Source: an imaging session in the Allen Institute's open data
# Coherent and noisy motion favour different PV interneurons

Taken together, the parvalbumin (PV) interneurons in this mouse's visual cortex seemed not to care whether dots on a screen streamed in one direction or moved incoherently. Their average response was nearly the same either way. Yet 28 of the 36 cells did care. Fifteen responded more as the motion became noisier, thirteen responded more as it became coherent, and in this sample the two effects nearly cancelled. Coherence changed which inhibitory cells responded most while hardly changing their average.

The division reached beyond the dots. The noise-preferring cells in particular fluctuated together in front of a blank screen, and in the first part of the session the two kinds behaved oppositely during a run. A separate surprise came when the mouse grew drowsy: most of its PV cells became more active, although their visual responses shrank.

## The cells and the experiment

Cortical PV cells are mostly fast-spiking basket cells, which collect excitation from many nearby pyramidal neurons and return inhibition to their cell bodies. They are often pictured as a gain control that follows the local average. Their connections are dense but not uniform: a PV cell most strongly inhibits the pyramidal cells that excite it strongly and share its visual selectivity (Znamenskiy and colleagues, Neuron, 2024).

The mouse, a female nearly five months old, expressed the calcium indicator GCaMP6s in PV cells. She was head-fixed on a running disc, with no task or reward. For 69 minutes a two-photon microscope followed two planes in each of four areas, 117 to 256 µm deep, in layer 2/3. There were 36 distinct cells with clear signals: 4 in primary visual cortex (V1), and 13, 9 and 10 in the anterolateral (AL), rostrolateral (RL) and anteromedial (AM) areas. Twelve cells that showed in two planes are counted once.

The session began with 12 minutes of small gratings that mapped receptive fields. Two minutes each of full-screen gratings, grey screen and black screen followed. Then came 2,024 one-second showings of bright moving dots on black, half a second apart. The dots filled the screen, or a small central patch, or both with different directions. The share of dots moving together, the coherence, was 100%, 60% or occasionally 0% (never with patch and background together). Stray screen light reached the microscope within about 30 ms of the logged onsets, confirming the timing.

Activity is given in points, one point being 1% of a cell's mean brightness above its surroundings. Responses to full-screen dots are measured against trials with only the small patch, which most cells barely saw.

The basic properties were unremarkable. Among 27 well-mapped cells, receptive fields were about 23° wide at half height in V1 (three cells) and 36° to 41° in the higher areas. Full-screen dots excited 30 cells, by a median of 16 points. They suppressed two, and three others responded more to the patch alone. The cells were not sparse. Before the dots began, a typical cell produced about 12 calcium peaks a minute, each about 1.4 s wide and 40 points high, probably swells in ongoing firing. A patch moving against its background altered the response of only five cells, but just two well-mapped receptive fields lay within 15° of the patch's centre, so the session says little about figure and ground.

## Coherence shifts activity from one set of cells to another

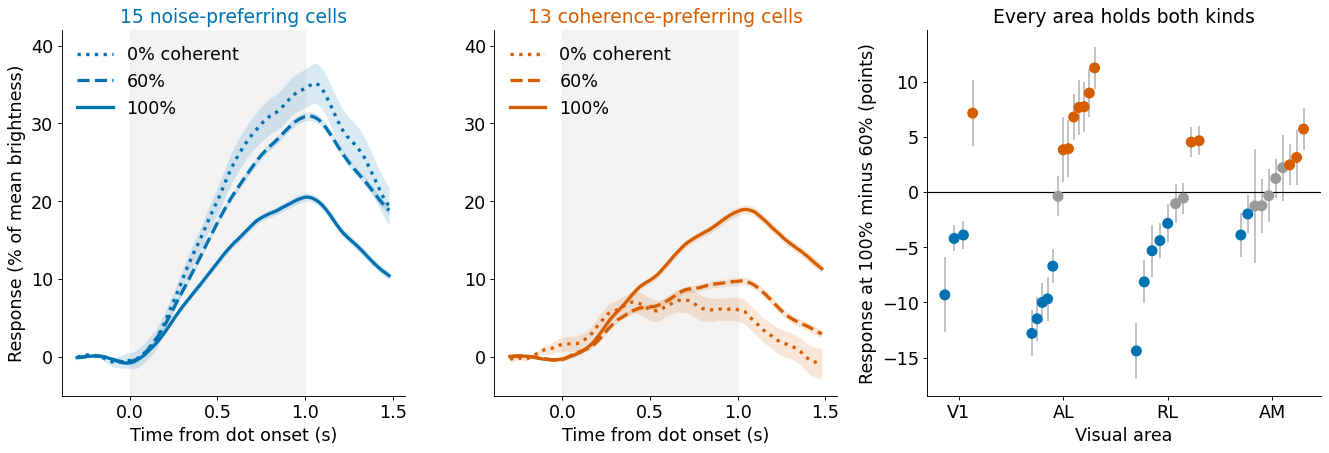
As coherence rose from 0% to 60% to 100%, the mean response of the 15 noise-preferring cells fell from 28 to 23 to 16 points. That of the 13 coherence-preferring cells climbed from 5 to 8 to 14. The mean of all 36 cells stayed near 14 (15.5, 14.3 and 13.4). Every area held both kinds, although V1's only coherence-preferring cell responded best to the patch alone. The preferences were strongest in AL and weakest in AM. The two kinds are the ends of a continuous range, and nothing here shows them to be distinct cell types.

The preferences were firm. They were defined from the 60% and 100% trials, yet 24 of the 28 cells continued their trend at 0%. All 28 kept their sign in both halves of the 51 minutes of dots. On held-out single trials, the pattern across cells distinguished 100% from 60% coherence 77% of the time, while the average across cells scored 50%, which is chance.

Brightness and behaviour do not explain this. The two coherences shed the same stray light, narrowed the pupil by the same 15% and were met with the same running speed. The preferences persisted when the mouse stood still and on trials without saccades or blinks. The surrounding mesh of fibres leaned the same way as the cell it surrounded, but with only about an eighth of the signal.

The cancellation was less firm than the preferences. In the still mouse, both coherences gave a mean response of 13 points. Running raised the response to 60% dots to 17 points and the response to 100% dots only to 14, and it moved 28 of the 36 cells towards noise. The average also leaned towards noise, by 3 to 4 points, on the minority of trials without a central patch.

Coherent motion is known to drive mouse visual cortex widely, especially areas such as AL and AM (Sit and Goard, Nature Communications, 2020). A preference for noise needs another explanation. A plausible one is pooling: noisy dots contain every direction, so they can recruit more of a PV cell's differently tuned inputs than a single direction can. Coherence-preferring cells may draw on a narrower set of inputs. Noisy dots may also flicker more, and this stimulus cannot separate a preference for flicker from a preference for mixed directions.

## Noise-preferring cells fluctuate together

Within an area, two cells of the same kind shared their trial-to-trial fluctuations with a mean correlation of 0.30, against 0.13 for cells of opposite kinds. The difference was already there before the first dot appeared: 0.36 against 0.16 on the grey screen, and 0.37 against 0.22 on the black one. Shuffled labels produced such gaps at most about once in a hundred tries. The distance between cells did not account for them, and the closeness of their receptive fields accounted for no more than a third.

The two kinds were not equally close-knit. During the dots, noise-preferring pairs correlated at 0.38 and coherence-preferring pairs at only 0.22. The five noise-preferring cells in AL formed an especially tight group, reaching about 0.65 on the blank screens, and outside AL the gap on those screens was too small to be sure of. Noise-preferring cells were even linked across areas, at about 0.3 on the blank screens against 0.15 to 0.2 for opposite pairs. Coherence-preferring cells in different areas had no such bond.

The noise-preferring cells therefore seem to share an input, and part of it reaches several areas. It could be a signal about movement or arousal, added to the selective local wiring between PV and pyramidal cells.

In AL the two kinds also looked at different parts of the screen. The five noise-preferring cells had receptive fields between 13° below and 3° above its centre, whereas four of the five well-mapped coherence-preferring cells looked 10° to 36° above it. The noise-preferring fields also lay farther to the rear, so height need not be what matters. This is only a hint from a few cells. The other areas showed no such relation, and in RL two cells of opposite kinds lay 49 µm apart. It also differs from Sit and Goard's maps of excitatory activity, in which coherence responses favoured the lower visual field in V1 and had no such gradient in AL.

## Most tuned cells favour motion that runs backward and down

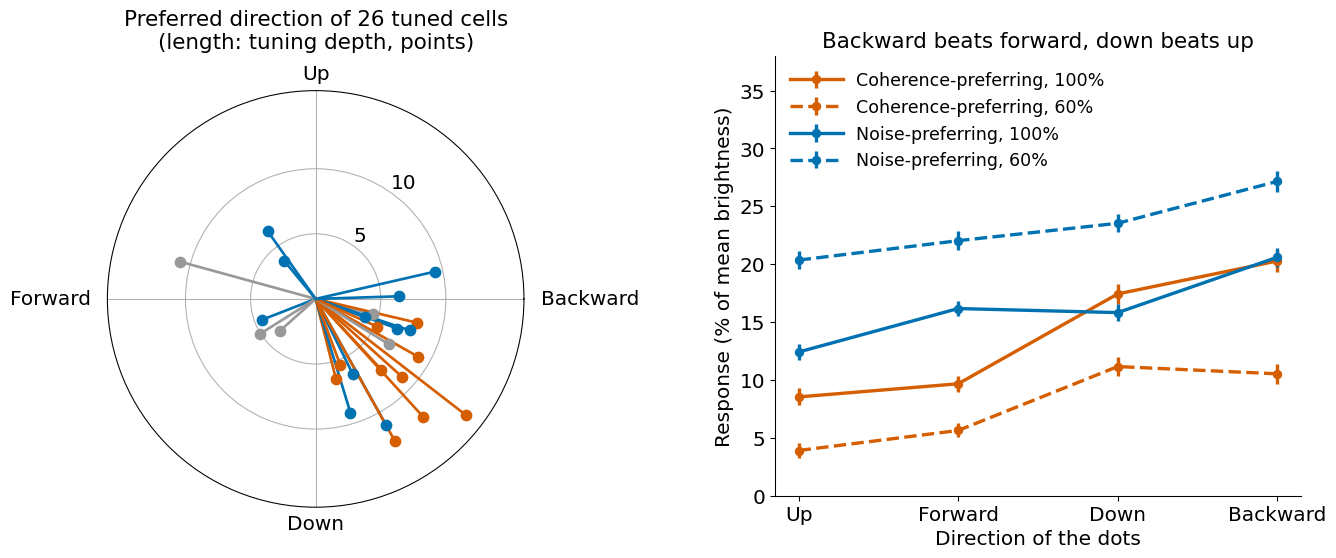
Twenty-six cells were tuned for the direction of fully coherent dots, and their preferences were bunched. Eighteen pointed into the quarter between downward and backward (nose to tail), where chance would put six or seven. All ten tuned coherence-preferring cells, orange in the figure, pointed there. The mean preference lay 47° below backward and shifted by only 2° between the halves of the dot period.

The tuning was broad, as is usual for PV cells. The population responded with 18 points to backward motion, 15 to downward, 12 to forward and 10 to upward. That was enough to identify which of the four had been shown on 63% of held-out trials, against 25% by chance. The bias depended partly on where the cells looked. Backward beat forward by about 10 points in the 17 well-mapped cells facing the front half of the screen, but by only 3 in the ten facing the rear half.

The mouse herself reacted to direction. Forward-moving dots sped her up by 3.8 cm/s on average and backward-moving dots slowed her by 1.9 cm/s, so the cells' favourite direction was not the one that made her run. Their mean preference was unchanged when she stood still. Her eye followed the dots by less than about half a degree per trial.

A cell that pools many inputs keeps whatever bias those inputs share, so the PV cells may reveal a tilt in the excitatory population around them. Backward and down is how the ground ahead streams past a running mouse, and it is tempting to see inhibition matched to self-generated motion. One result goes against a close match. The AL cells that looked at the upper part of the screen also preferred backward and down, although running should carry that part of the scene backward and up.

## The two kinds part ways during a run, in one setting

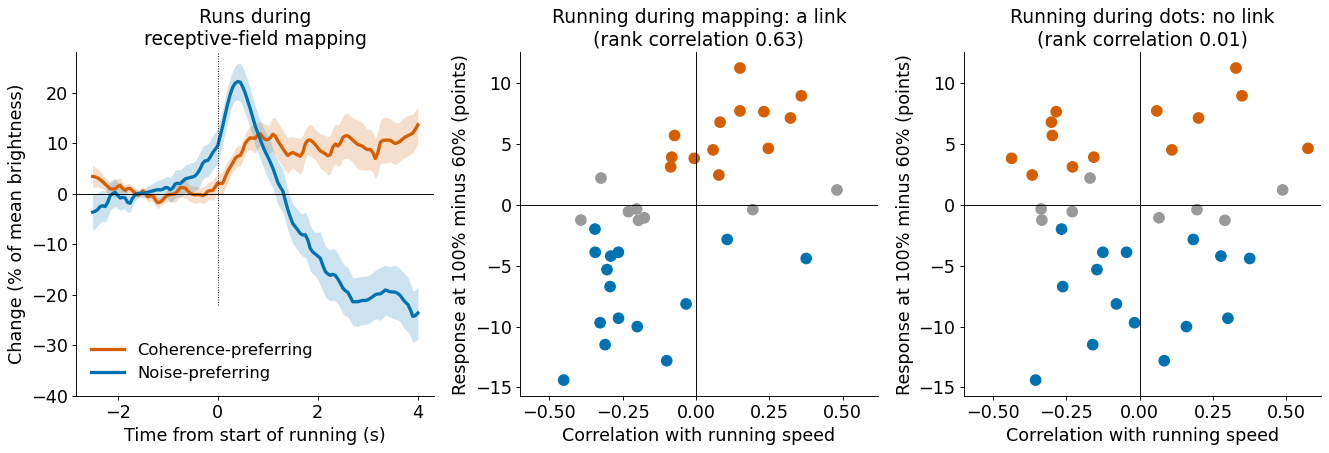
During receptive-field mapping, the mouse made 17 sustained runs from a standstill. The noise-preferring cells gave a burst that peaked at 22 points 0.4 s after she set off. By the third and fourth seconds they had sunk 15 to 21 points below their starting level, depending on which runs are counted. The coherence-preferring cells rose by about 10 points and stayed up.

A cell's correlation with running speed in these first 12 minutes predicted its later coherence preference, with a rank correlation of 0.63. Speed was negatively related to activity in 13 of the 15 noise-preferring cells and in only 4 of the 13 coherence-preferring ones. The link appeared in both halves of the mapping period, and it survived allowance for area, depth, receptive-field position and gaze. The opening burst did not need an eye movement. Across the session, the 19 cells that peaked early in a run did so equally with and without a saccade, while small bright specks in the same images changed by only about one point. Later in the mapping runs the specks dimmed by a median of 4 points, so a small part of the fall may be optical.

The link was not general, however. For running during the dots the rank correlation was 0.01, and the noise-preferring cells no longer sank below their starting level during a run. The link was also absent on the grey screen (0.00), where most cells of both kinds dimmed with speed, and weak on the black one (0.29), though those periods were short.

Other work has shown that running suppresses most superficial PV cells in V1 in front of a grey screen and tends to excite deeper ones (Dipoppa and colleagues, Neuron, 2018). This session suggests that under some stimuli the sign can also be tied to a cell's visual preference. One guess is that running brings noise-preferring cells brief excitation followed by lasting inhibition, and that during the dots their enlarged visual response hides the inhibition.

## Outward saccades excite more cells than saccades back

The eye had a home position. It repeatedly jumped an estimated 10° towards the side and came back a median of 1.2 s later. The outward jumps tended to come as the mouse slowed or paused, and the returns as she sped up again. While the eye was away, receptive fields moved with it across the screen, by a median of 13°, in all 18 cells where this could be measured, as expected of fields anchored to the retina.

Among 640 saccades, the outward ones excited 14 cells, by about 8 points, and suppressed four, over and above the effects of running. Return saccades excited six and suppressed three, leaving the average almost unchanged. These responses were unrelated to coherence preference.

V1 is known to receive a non-visual, direction-specific saccade signal from the pulvinar nucleus of the thalamus (Miura and Scanziani, Nature, 2022). Such a signal could produce this asymmetry. So could the shifting retinal image, or a small body movement accompanying the outward glance.

## Drowsy rest raises PV activity and weakens visual responses

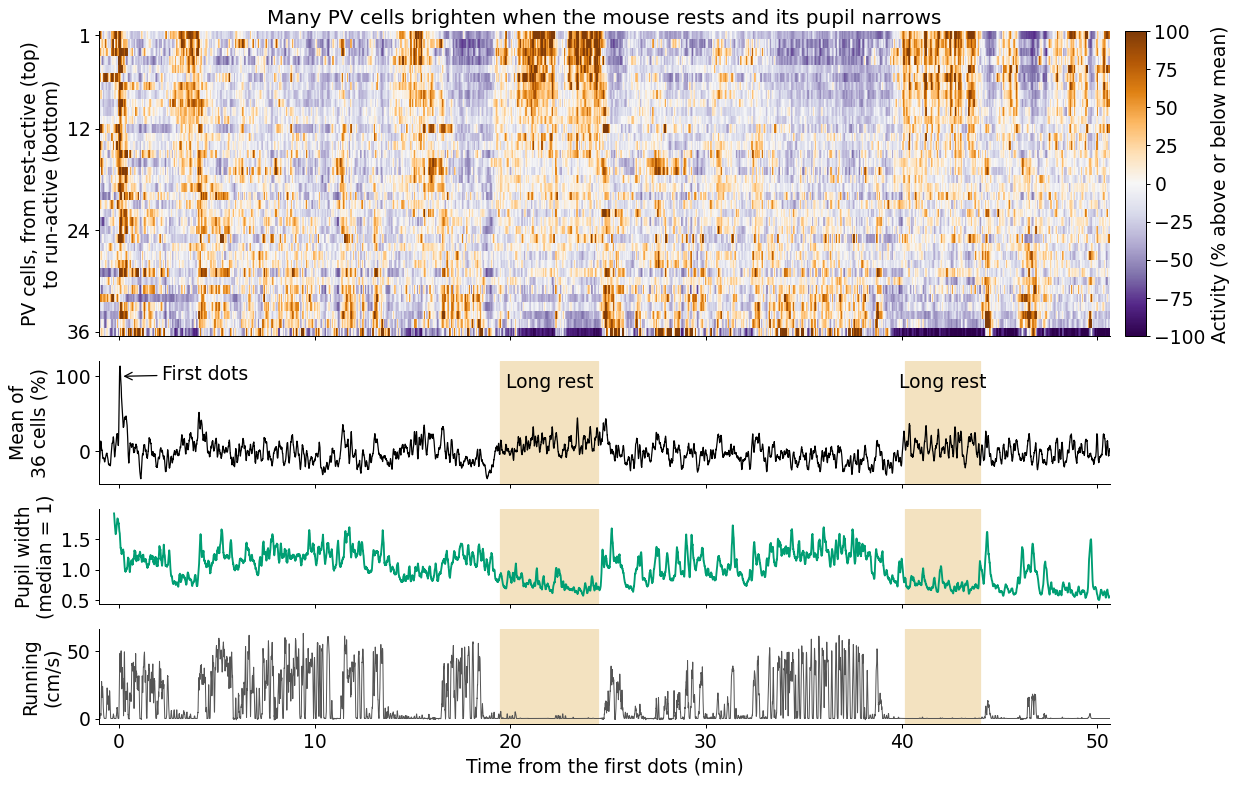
The mouse ran for about a third of the dot period, and twice settled into rests of several minutes. In the third of her still time with the smallest pupil, she looked drowsy. The pupil was half its running width, the eyelids were a third narrower than in alert stillness, and saccades fell from 11 a minute during running to 0.1.

Compared with alert stillness, when the pupil was wide, 23 cells were more active in this state and five were less active. The median change was a rise of 21 points, larger than the typical response to the dots, and it appeared in all four areas. Two-thirds of the drowsy time fell in the last 12 minutes, but the rise was just as large earlier. The population was least active in the middle of the arousal range. It stood 6 points above its mean in drowsiness, 12 below in alert stillness and 2 below during running.

Individual cells repeated their behaviour closely in the two long rests (rank correlation 0.94). Fifteen were more than 20% brighter in both rests than in the active spells around them, and a few doubled or tripled. Six were more than 20% dimmer in both. The drowsy rise had little to do with coherence preference (rank correlation 0.20), so it divides the population along a second line.

The extra activity was not a larger response to the dots. In the 20 cells that rose most, the dots added 21 points during running, 16 in alert stillness and only 9 in drowsiness. The smaller pupil and drooping lids may explain part of that loss. The loss also argues against a simple shift of focus, which would brighten baseline and response together, as does the presence of rising and falling cells in a single plane. Ten bright specks changed by a median of one point. Three of them, all in AM, did brighten slowly during rests, by 8 to 50 points, so part of the rise there may be optical. Without AM, the cells' median rise was still 21 points.

Strong cholinergic input is known to suppress many PV cells, probably by recruiting other interneurons that inhibit them (Alitto and Dan, Frontiers in Systems Neuroscience, 2013). Drowsiness may release them from that suppression. Drowsy cortex also tends to fire in synchronous bursts, which could raise calcium more than it raises the mean spike rate. The modestly higher shared fluctuation within areas, 0.26 against 0.20 in alert stillness, fits that idea.

## The first dots set off the largest event of the session

When dots first appeared after two minutes of black screen, 32 of the 36 cells brightened, and the population rose by 96 points over the first few seconds. It peaked at 2.3 s, at 139 points above its mean (the figure above smooths the peak), whereas nothing elsewhere in the session much exceeded 60. The surge was gone in about 30 s. After that the response hardly wore down: on running trials it stayed at about 16 points for the next 40 minutes.

That first showing was only the small patch. The population had already risen by about 90 points when the first full-screen dots arrived 1.5 s later, and cells with receptive fields more than 25° from the patch's centre had risen by about 75. Later in the session, the same patch moved the population by only a few points.

The mouse broke into a run within a second, but an ordinary start of running raised the population by only 5 points. When the screen had turned black she ran about as fast, and the population did not rise. The end of a stimulus was generally a weak event. After each showing of full-screen dots, 33 cells declined and only two rebounded, both of them AM cells that the dots had suppressed.

The first full-screen gratings produced a smaller surge, 46 points, that lasted about 6 s. Three of the four V1 cells were then held 57% to 73% below their brightness in the neighbouring periods, even at moments when the eye was open. The eye was narrowed or shut for 44% of that block, so it gives no trustworthy picture of grating tuning.

Each transition happened once, and the first dots combined novelty with a wide pupil and a dark-adapted retina. Because the surge spread far beyond the cells that looked at the patch, one guess is a cortex-wide alerting signal. Another is that light scattered in a sensitive eye excited much of the retina. For most of the session that followed, the PV cells' average moved within a much narrower range, while coherence, running and drowsiness shaped which of them were most active. Whether the pyramidal cells they inhibit divide along the same lines is the main question this one mouse leaves open.

